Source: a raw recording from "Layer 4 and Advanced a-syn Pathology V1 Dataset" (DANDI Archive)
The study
Alpha-synuclein preformed fibrils, which seed Lewy-like aggregates, were injected into mouse primary visual cortex (V1), and neuronal calcium was imaged there in living mice: layer 4 at 3-6 months after injection, and another mouse line at a later stage.

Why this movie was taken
It is one of many runs collected to follow V1 activity over months. This is a spontaneous activity run, not a visual stimulation run, in live Scnn1a-Cre:GCaMP8s mouse 1269, 4 months after injection. The file does not say whether this mouse received fibrils or was a control. Two-photon imaging of GCaMP8s, targeted mainly to layer 4 excitatory neurons; it brightens when they fire and does not label aggregates. Left panel: fluorescence, fixed contrast. Right panel: dF/F in the same field, against each pixel's 30th percentile in the clip, 0% (black) to +99% (white); fine speckle is noise, embossed edges are tissue motion. The clip is a 59.6 s excerpt (raw frames 1924-2523 of 3000, 10 per s), 4 raw frames averaged per shown frame (0.4 s), so faster events are blurred. Frames were rigidly aligned (largest shift 1 px) and smoothed; bleaching was not corrected. Scale not recorded; the view may be rotated or mirrored.

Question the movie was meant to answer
Which cells, if any, change in brightness during spontaneous activity, when, how often, and are changes shared between cells?

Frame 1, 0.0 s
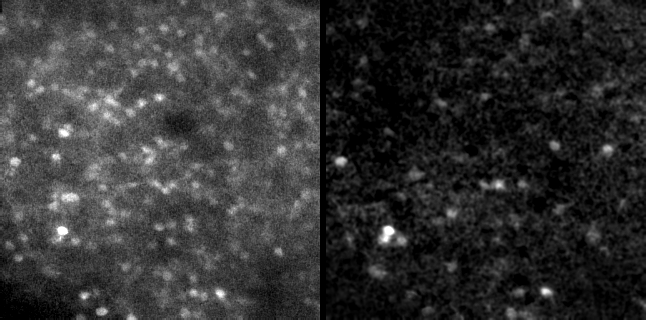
These are layer 4 excitatory neurons in the visual cortex of a living mouse, most of them seen as small round cell bodies in a diffuse haze of out-of-focus cells and fine processes. In V1 generally, layer 4 receives visual thalamic input, amplifies it through recurrent excitation under inhibitory control, and passes it to the upper layers. Without a stimulus programme, firing can still arise from thalamic drive, local recurrence and shifts in arousal. Each burst of spikes admits calcium, which GCaMP8s reports as a brightening that outlasts the spikes. Alpha-synuclein seeding might alter this balance by disturbing synapses, but this mouse's treatment is unknown and aggregates are unlabelled, so the run can only show how these cells fire.

At the start, activity is sparse and uneven. Dozens of somata are visible in raw fluorescence, where brightness mixes expression with calcium, yet only a few stand well above their own baseline. The strongest is a tight group of two or three touching bodies, with one nearly saturating dF/F; their shared signal could be co-firing or fluorescence spilling between neighbours. A separate cell near one edge, a short row mid-field and a few scattered cells are also raised. The dark, cell-free patch is probably a blood vessel or its shadow. One frame cannot show whether these cells are rising or decaying, or truly synchronous.

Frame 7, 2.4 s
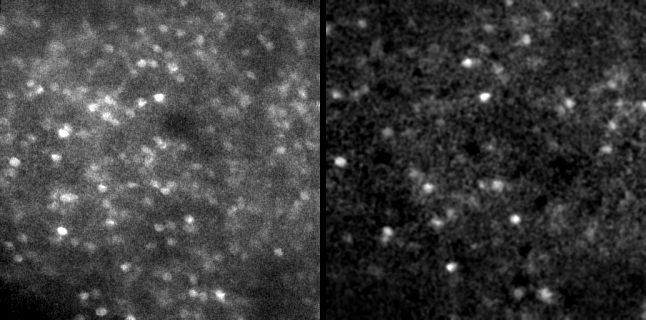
Activity spreads across the layer 4 cells over about 2 s rather than arriving as one synchronous burst. Members of the tight group fade at different rates: the body touching the brightest one loses most of its signal by 0.8 s, while the brightest still holds about three-quarters of its dF/F at 2.4 s. That favours separate neurons over pure spillover, and probably some continued spiking in the slower one. Nearby, another cell brightens by 0.4 s, peaks around 0.8 s and is back near its starting level by 2.0-2.4 s, a complete transient consistent with a brief spike burst followed by calcium clearance.

Other neurons rise in staggered order: one in the lower field by 0.4 s, one right of it by 0.8 s and one in mid-field by 1.2 s. A cell beside the dark patch climbs steadily to 2.4 s, probably because repeated spikes add calcium faster than it is cleared. The edge cell dims, then brightens again, so it probably fired twice.

By 2.4 s many separated somata and the surrounding haze are climbing together. The somata stand out against their immediate surroundings, so haze alone does not explain them. Shared drive, for example a rise in arousal, could recruit them; a slow focus shift could also bring cells into view.

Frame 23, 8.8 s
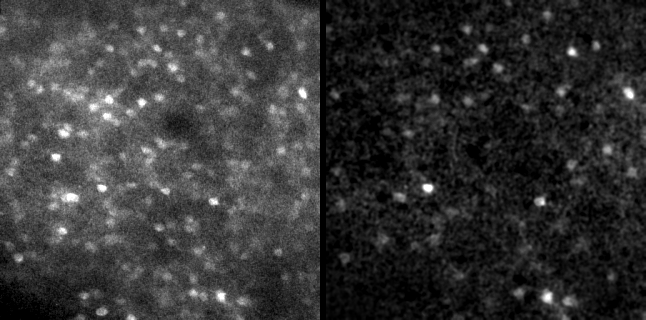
A large share of the visible layer 4 neurons is now raised at the same time, in a broad active spell that lasts to about 8 s. Roughly 35 of some 240 somata stand well above their surroundings in most frames, climbing between 2.4 and 3.6 s and starting to fall together after 8 s. Within that shared envelope each neuron keeps its own timing. Above the dark patch, a touching pair is near saturation by 3.2 s, an adjacent cell by 4.4 s, and a third peaks around 7.2 s; all are falling by 8.8 s. In the brain, GCaMP8s loses half a single-spike signal in about 200 ms (PMC10060165), so signals this long probably need repeated spiking.

The cell beside the dark patch, the edge cell and two lower-field cells fade gradually rather than dropping out, while a mid-field cell is saturated from 6.8 s on and a lower-field cell strengthens to match it. New cells join: one by 6.8 s, and two more between 8.4 and 8.8 s.

Thalamic drive, recurrent excitation or arousal could sustain such a spell. A slow focus shift may add to it, because a few bright somata are unusually dim meanwhile, although focus alone would not give each cell a different peak time.

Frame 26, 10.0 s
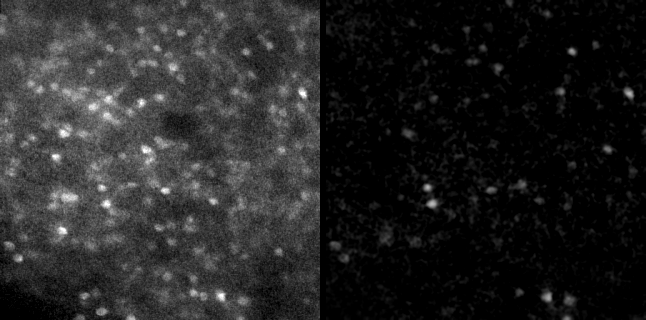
The broad active spell ends: dozens of layer 4 neurons lose calcium signal together while a few start new firing. Among the roughly 50 cells that carried the spell, about half are still above half their own peak at 8.8 s but only a third at 9.6 s. They fall relative to their surroundings, so the loss is not just the haze dropping. A fall shared by so many cells fits withdrawal of a common drive, though a gradual focus change could contribute.

The mid-field cell saturated since 6.8 s holds through 9.2 s and then drops sharply by 9.6 s, as its calcium clears once spiking slows or stops. Just as it fades, a close neighbour that had been near baseline brightens by 9.6 s and becomes the stronger of the two. The opposite time courses argue for separate neurons rather than fluorescence spillover; local excitation could link them, but one sequence cannot exclude coincidence.

A cell farther across fades almost to baseline, while two cells near it and one at the lower edge rise modestly by 9.6 s. The persistent lower-field cell and its neighbour remain raised but are weakening.

Between 9.6 and 10.0 s the haze drops almost everywhere, from reduced neuropil activity or a slight focus change.

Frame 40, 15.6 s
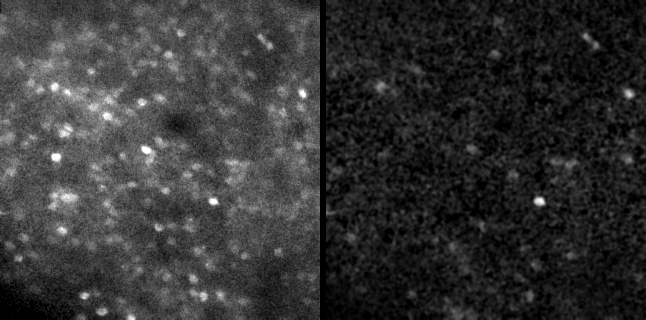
The last of the broad spell dies away and activity settles into a different, small set of neurons. None of the cells that carried the spell is above half its peak by 12.0 s, and the group reaches baseline by about 13 s. This joint decline over roughly 5 s is much slower than GCaMP8s decay after a spike, so firing probably tapered off or the focal plane crept. The second reading gains weight because about 15 other somata, dim until now, become brighter between 12.8 and 14.4 s and mostly stay so.

By 11.6 s the mid-field neuron that flashed at 8.8 s fires again, far more strongly, reaching near-saturating dF/F at 12.0 s. It declines only slowly to 15.6 s, so it probably keeps spiking rather than decaying from one burst. A cell below the dark patch rises from 12.0 s to a plateau near 50% and is still about 30% up at 15.6 s.

Two touching bodies on the far side brighten faintly at 12.8 s, strongly by 13.6 s, and dim together by 15.6 s. Shared input and spillover both fit. Two far-edge cells also strengthen around 13.6 s; one then fades while the other stays raised. The haze rises again without a matching population burst.

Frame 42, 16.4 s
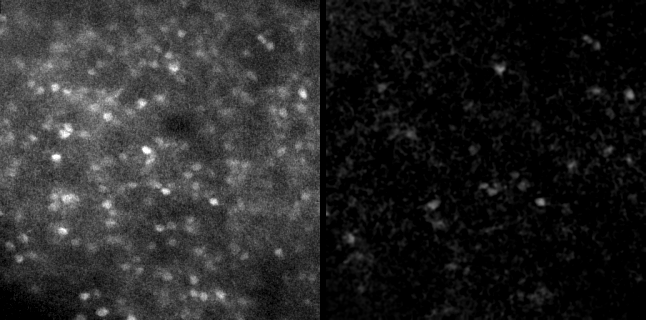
Several scattered layer 4 neurons now begin firing within the same 0.4 s, a much sharper shared onset than the gradual recruitment of the opening seconds. At 16.0 s five somata rise from near baseline to about 40-50% dF/F: one above the dark patch, one on the near side, and three in mid-field. Most are far enough apart that fluorescence spillover cannot link them, and the haze has barely changed, so focus is an unlikely cause. A common thalamic or recurrent input is plausible, but five joint onsets is only about the most that unrelated timing would produce in this clip, and averaging hides the true spike order.

By 16.4 s all five have begun to fade, the one above the dark patch least. The long-active mid-field cell, nearly saturating at 15.6 s, now falls in steps, probably because its spiking has slowed and calcium is being cleared.

Faint bodies beside the mid-field group and on the far side also emerge at 16.4 s, but the haze drops sharply in that frame, so a small focus shift may have revealed or dimmed some cells.

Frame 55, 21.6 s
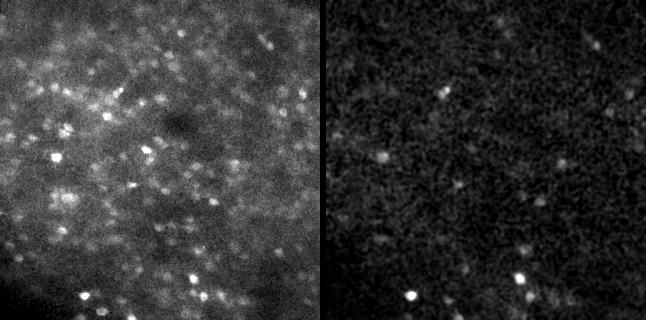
Activity moves to a small cluster of layer 4 neurons near the lower edge, with the sharpest joint onset so far. The shared onset at 16.0 s did not recruit a wider burst: the cell above the dark patch and most of the mid-field group are fading toward baseline by 18.0 s. The mid-field neuron that had fallen to about 27% by 17.2 s then jumps to near-saturating dF/F at 17.6 s and decays until 21.6 s, its third bout, consistent with strong firing followed by slowing spikes and calcium clearance.

At 19.2 s three lower-edge somata, barely raised at 18.8 s, leap to 70-96% dF/F within one 0.4 s step, and three weaker somata elsewhere step up with them. One of the strong three is well separated from the other two, so spillover cannot explain it. Six joint onsets is more than unrelated timing would be expected to give here, so common input is likely, although the haze rises in the same frame. They soon differ in strength: two stay near saturation, probably through continued spiking, while the third holds at about 55-75%. All three keep their signal when the haze drops at 20.0 s, arguing against refocusing.

By 21.6 s a compact, elongated signal, perhaps two touching cells, appears on the near side of the dark patch, and a near-side cell strengthens.

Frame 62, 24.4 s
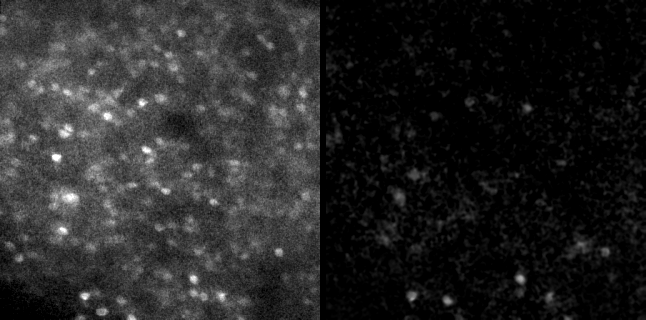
The lower-edge layer 4 neurons wind down at different rates while new cells take over. One of the two near-saturated somata drops sharply by 22.4 s and is faint by 24.0 s. It then brightens again at 24.4 s although the haze has fallen, which favours renewed spiking over refocusing. Its partner declines slowly without disappearing, probably because some spiking continues, so any input they shared no longer keeps them in step.

The elongated signal fades by 23.2 s. Its continuous, tapered form at 22.0-22.4 s makes one soma with a process as plausible as the touching pair I suggested. The near-side cell outlasts it, clearing by 24.0 s.

New activity is staggered and mostly modest: a near-side patch and a far-side cell rise by 23.6 s, then two more lower-edge cells by 24.0 s. Embossed edges near the near-side patch at 23.6 s point to some tissue motion, so that rise is less certain than the compact somatic ones. No population burst appears.

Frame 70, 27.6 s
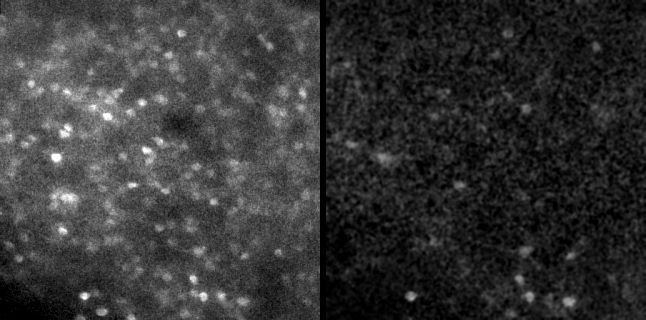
One neuron fires a brief, strong burst while the field around it quietens, and then a scattered group becomes active. It is the same mid-field soma that was bright at 12.0 and 17.6-18.0 s: it rises from baseline to above 80% dF/F by 25.6 s, so it keeps returning in separate bouts, probably because its own input or excitability favours it. It still stands out at 26.0 s, when the haze almost vanishes, so refocusing is unlikely. By 26.4 s it has dropped sharply, and by 27.2 s it is near baseline, as expected if spiking stops and calcium clears.

At the lower edge, one neuron stays raised throughout, probably by repeated spiking, while another is lost by 25.6 s. A third appears by 25.6 s, weakens, then brightens again at 27.6 s, suggesting a second burst.

Between 26.4 and 27.2 s, several separated somata rise: one in mid-field, two on the near side and others toward the lower edge. Spillover cannot link them all, and shared input is plausible. However, the haze rises too, so neuropil activity or a focus shift may contribute. One of these cells fades by 27.6 s while a neighbour strengthens, so even this grouping is loose.

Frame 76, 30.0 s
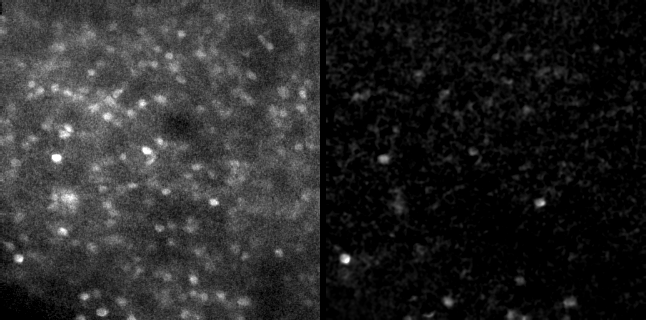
The layer 4 group from 27.2 s breaks up, and the strongest firing moves to a neuron at the near-side lower edge that had been quiet since about 13 s. This cell goes from near baseline at 28.8 s to near-saturating dF/F by 29.2 s and dims only slightly by 30.0 s, probably from a strong burst followed by calcium clearance or some further spiking.

Other cells keep their own timing. The mid-field neuron that burst at 25.6 s rises again at 28.0 s, weakens by 28.8 s and brightens once more at 29.6 s, so its repeated bouts now come only about 2 s apart. One lower-edge cell is lost by 28.8 s, while a neighbour peaks at 29.2 s and then fades. The near-side cell stays raised, probably through repeated spiking.

A diffuse patch between the near-side cell and the new edge cell brightens at 29.2-29.6 s without a compact soma, so neuropil or an out-of-focus cell is likely. The haze falls sharply at 30.0 s, but the edge, near-side and mid-field somata remain bright, arguing against refocusing as their cause.

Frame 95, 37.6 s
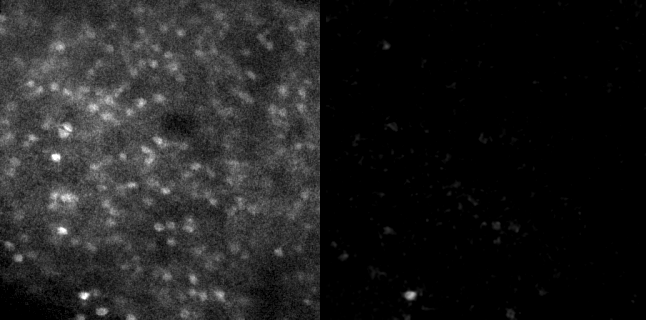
Firing passes among a few layer 4 neurons without building into a population burst. The near-side cell strengthens to near-saturating dF/F at 30.8 s, falls almost to baseline by 34.4 s, then partly recovers at 35.2 s; the haze rises too, so renewed spiking is only probable. Meanwhile the lower-edge cell that dominated at 30.0 s has dimmed by 31.2 s. Its immediate neighbour then flares from near baseline at 33.2 s and has largely faded by 35.2 s, as expected for a short, strong burst followed by calcium clearance. Because the first cell stays dim during this flare, these are separate neurons rather than one shared signal.

Farther along the lower edge, another neuron fires twice: it climbs from 31.6 s to about 90% at 32.8-33.2 s, fades by 34.0 s and rises again at 34.8 s. An upper near-side cell rises over the same steps and peaks at 33.2 s, though slower fading sets it apart. The mid-field cell decays gradually and is lost by 35.2 s.

By 37.6 s the field is quiet except for another lower-edge neuron. Modestly raised at 35.2 s and fainter at 36.4 s, it strengthens from 36.8 s and surges at 37.6 s in an almost haze-free field, which favours a fresh burst over refocusing.

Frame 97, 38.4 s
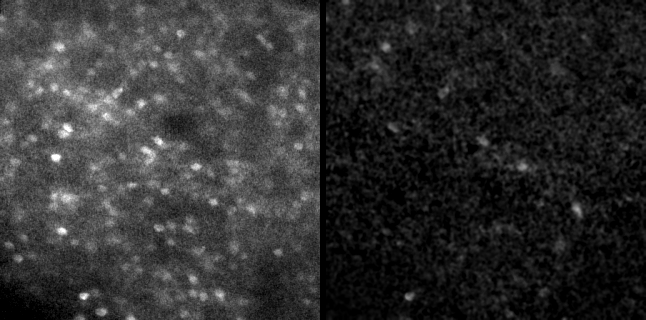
A loose, scattered set of layer 4 neurons becomes active as the lower-edge burst winds down. The lower-edge cell dims stepwise from 37.6 to 38.4 s even though the haze has risen, so its fall is real and fits calcium clearance after spiking slows.

By 38.0 s separated somata stand out beside the dark patch, on the near side and farther across the lower field; the upper near-side cell, already faintly raised, also stays up. Spillover cannot link them and shared input is plausible, but the haze returns in the same frame, so refocusing may exaggerate this apparent joint onset. The near-side signal is least certain: it sits on a touching pair whose outline changes, and it fades by 38.4 s.

A mid-field neuron is better evidence of new firing. Faint at 38.0 s, it strengthens by 38.4 s with little further change in haze, so it probably trails its neighbours rather than firing in step. Another weak soma emerges in the upper field. All remain modest, well short of a population burst.

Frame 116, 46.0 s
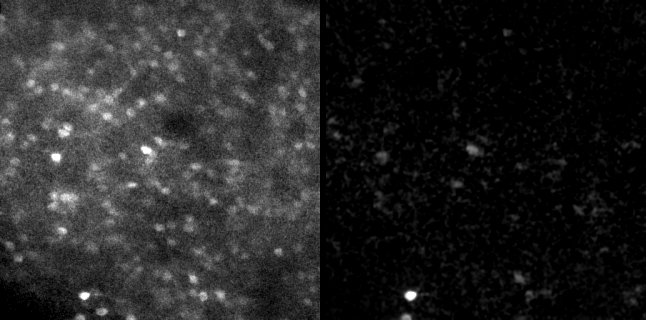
The layer 4 population passes through a broad spell of modest, overlapping activity, the widest since the strong spell of the first 9 s, then contracts to one strong burst. The mid-field neuron keeps strengthening to 39.6-40.0 s and stays raised until 42.8 s, probably through repeated spiking. A lower-field cluster also appears by 39.6 s and persists, but its members fade unequally; one strengthens again at 44.8 s. About a dozen separated somata stand out at 40.8-42.4 s, which would fit shared input or a shift in arousal, but the haze is raised too, so a focus change may enlarge this group.

As the haze falls, the same near-side cell that peaked at 22.0 and 30.8 s goes from near baseline at 42.4 s to a bright signal at 43.6 s, stays high for about a second and decays by 45.6 s.

The lower-edge neuron last seen fading at 38.4 s is lost by 40.8 s. It jumps back from baseline between 43.6 and 44.0 s, holds near 50%, then strengthens again and nearly saturates at 46.0 s in an almost haze-free field, so this is a second burst that built in two steps. Its edge neighbour was already raised at 43.6 s, which suggests separate timing.

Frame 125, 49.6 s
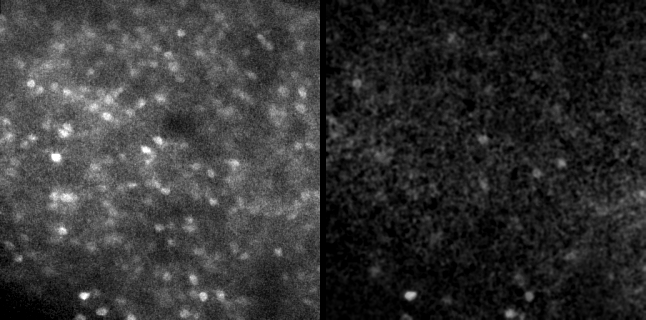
One lower-edge layer 4 neuron sustains its response while smaller transients pass among other cells. It stays near saturation through 48.0 s and is still bright at 49.6 s, too slow for GCaMP8s decay from one burst, so it probably keeps spiking at a falling rate.

Farther along the lower edge, two separated somata strengthen together around 47.2-48.0 s, possibly through shared input. Both dim by 48.4 s despite the haze, so their decline is real. Only one is clearly raised again at 49.6 s, when another cell at the edge also appears.

Beside the dark patch, the long-active neuron fades after 48.0 s as its neighbour emerges, standing alone by 49.6 s. A far-side neuron rises by 47.2 s and peaks near 48.4 s; an adjacent cell follows weakly, clearest at 49.6 s. These offset time courses favour separate neurons, though local excitation remains a guess.

The haze returns at 49.6 s, strongest in a diffuse far-edge patch, perhaps neuropil activity or refocusing.

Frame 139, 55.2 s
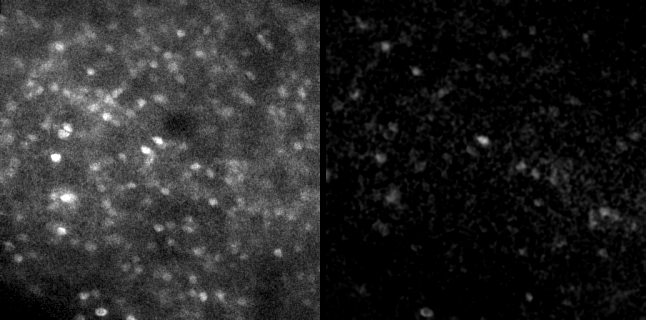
The layer 4 neurons lose their dominant burst, and firing passes to a few cells around the dark patch and on the near side. The lower-edge neuron falls from bright to faint between 49.6 and 50.4 s, and by 54.4 s it no longer stands out, as expected once its sustained spiking ends and calcium clears.

A near-side soma, faintly raised at first, peaks near 52.4 s and stays modestly raised to 55.2 s, probably through further spiking. Below the dark patch, a neuron joins its already active neighbour at 52.4 s. Both are clear at 54.4 s and dim by 55.2 s; local excitation could connect them, but so could common input.

The flare in the near-side touching group at 53.2 s coincides with crescent-shaped edges on several cells, so brief tissue motion may explain much of it. Firmer evidence comes from the neuron beside the dark patch, which rises again by 54.4 s and strengthens at 55.2 s as the haze collapses, as do two upper near-side cells. Their overlap fits shared input, but remains far from a population burst.

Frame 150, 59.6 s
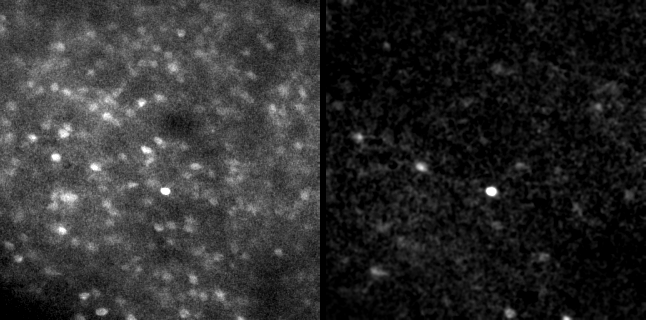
One mid-field layer 4 neuron now fires strongly as the group around the dark patch winds down. This neuron is at baseline at 56.8 s, bright by 57.6 s and near saturation from 58.0 to 59.6 s. A plateau that long probably needs continued spiking. It holds while the haze rises and falls, so refocusing cannot explain it.

The neuron beside the dark patch dims by 56.0 s as its neighbour briefly becomes the stronger of the two, and both then fade. One upper near-side cell peaks around 56.0-56.8 s and declines slowly, while a lower-edge cell drops from its 56.0 s peak within about a second.

By 59.6 s two separated near-side somata brighten together. One had shown a weak, earlier rise, so this is probably renewed firing. Shared input is possible, but the mid-field neuron began about 2 s before them. The excerpt thus ends in the regime that has held since about 13 s: sparse, mostly staggered firing, often repeated in the same cell, with a few small joint onsets and nothing like the broad raised spell of the first 9 s.

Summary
Layer 4 excitatory neurons in V1 fire on thalamic and recurrent input, which inhibition normally keeps sparse. Spikes admit calcium, which GCaMP8s reports as somatic brightening. Here, without a stimulus programme, the clip falls into two regimes. From about 3 to 8 s some 35 of 240 somata were raised together, each with its own peak time; they fell together between 8 and 13 s. After that only a handful at a time stood out. A mid-field neuron held a bright signal from 11.6 to 15.6 s and returned at 17.6 s. Five somata rose together at 16.0 s, and three lower-edge neurons leapt up at 19.2 s with three weaker cells. Short, strong transients appeared at 25.6 and 33.2 s. About a dozen cells were modestly raised at 40.8-42.4 s, before one lower-edge neuron dominated from 46.0 to 49.6 s. Another mid-field neuron stayed bright at 57.6-59.6 s. Decays fit slowing spikes and calcium clearance; the circuit causes were not observed.

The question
The movie answers this largely. Many scattered neurons brighten, for about a second to several seconds. Several repeat: one mid-field neuron at 8.8, 11.6, 17.6, 25.6, 28.0 and 29.6 s, a near-side neuron around 22.0, 30.8, 43.6 and 52.4 s, and a lower-edge neuron at 19.2, 37.6 and 44.0-46.0 s. Sharing takes two forms. The broad early spell is the largest, but part of it may be a focus change. The sharpest joint onset is at 19.2 s, beyond what unrelated timing would be expected to give; 16.0 s is borderline, and 26.8, 38.0 and 40.8-42.4 s are weaker. After 13 s no population burst appears. Spike order and true rates need faster traces. In other work, fibril-seeded mice showed raised, more synchronous activity in somatosensory layer 2/3 (PMC8643497), but with treatment unknown nothing here can be read that way.

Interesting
Why do dozens of cells stay up together and then fade over about 5 s? A shared active state, for example arousal, would explain the overlap and the differing peak times. A slow axial shift would explain why about 15 cells did the reverse, brightening as the others faded. Such shifts of several microns occur in V1 of behaving mice, though somata are affected relatively little (PMC7318612). I am confident in the event, not in its cause. Pupil and running records, volumetric imaging and a calcium-insensitive label would separate them.

Some neurons stay bright for 2-4 s (11.6-15.6, 46.0-49.6, 57.6-59.6 s), while others clear within about 1-2 s. GCaMP8s halves in about 200 ms after a spike in mouse brain (PMC10060165), so long signals probably mean sustained drive or excitability, or slow calcium clearance. Faster imaging with cell-attached recording would tell.

Close neighbours sometimes alternate, as at 9.2-10.0 and 31.2-35.2 s. This could reflect local excitation, competition through inhibition, or chance. Confidence in separate timing is good, but in a connection low. Shuffle tests on the whole run, then single-cell optogenetic stimulation, would test it.

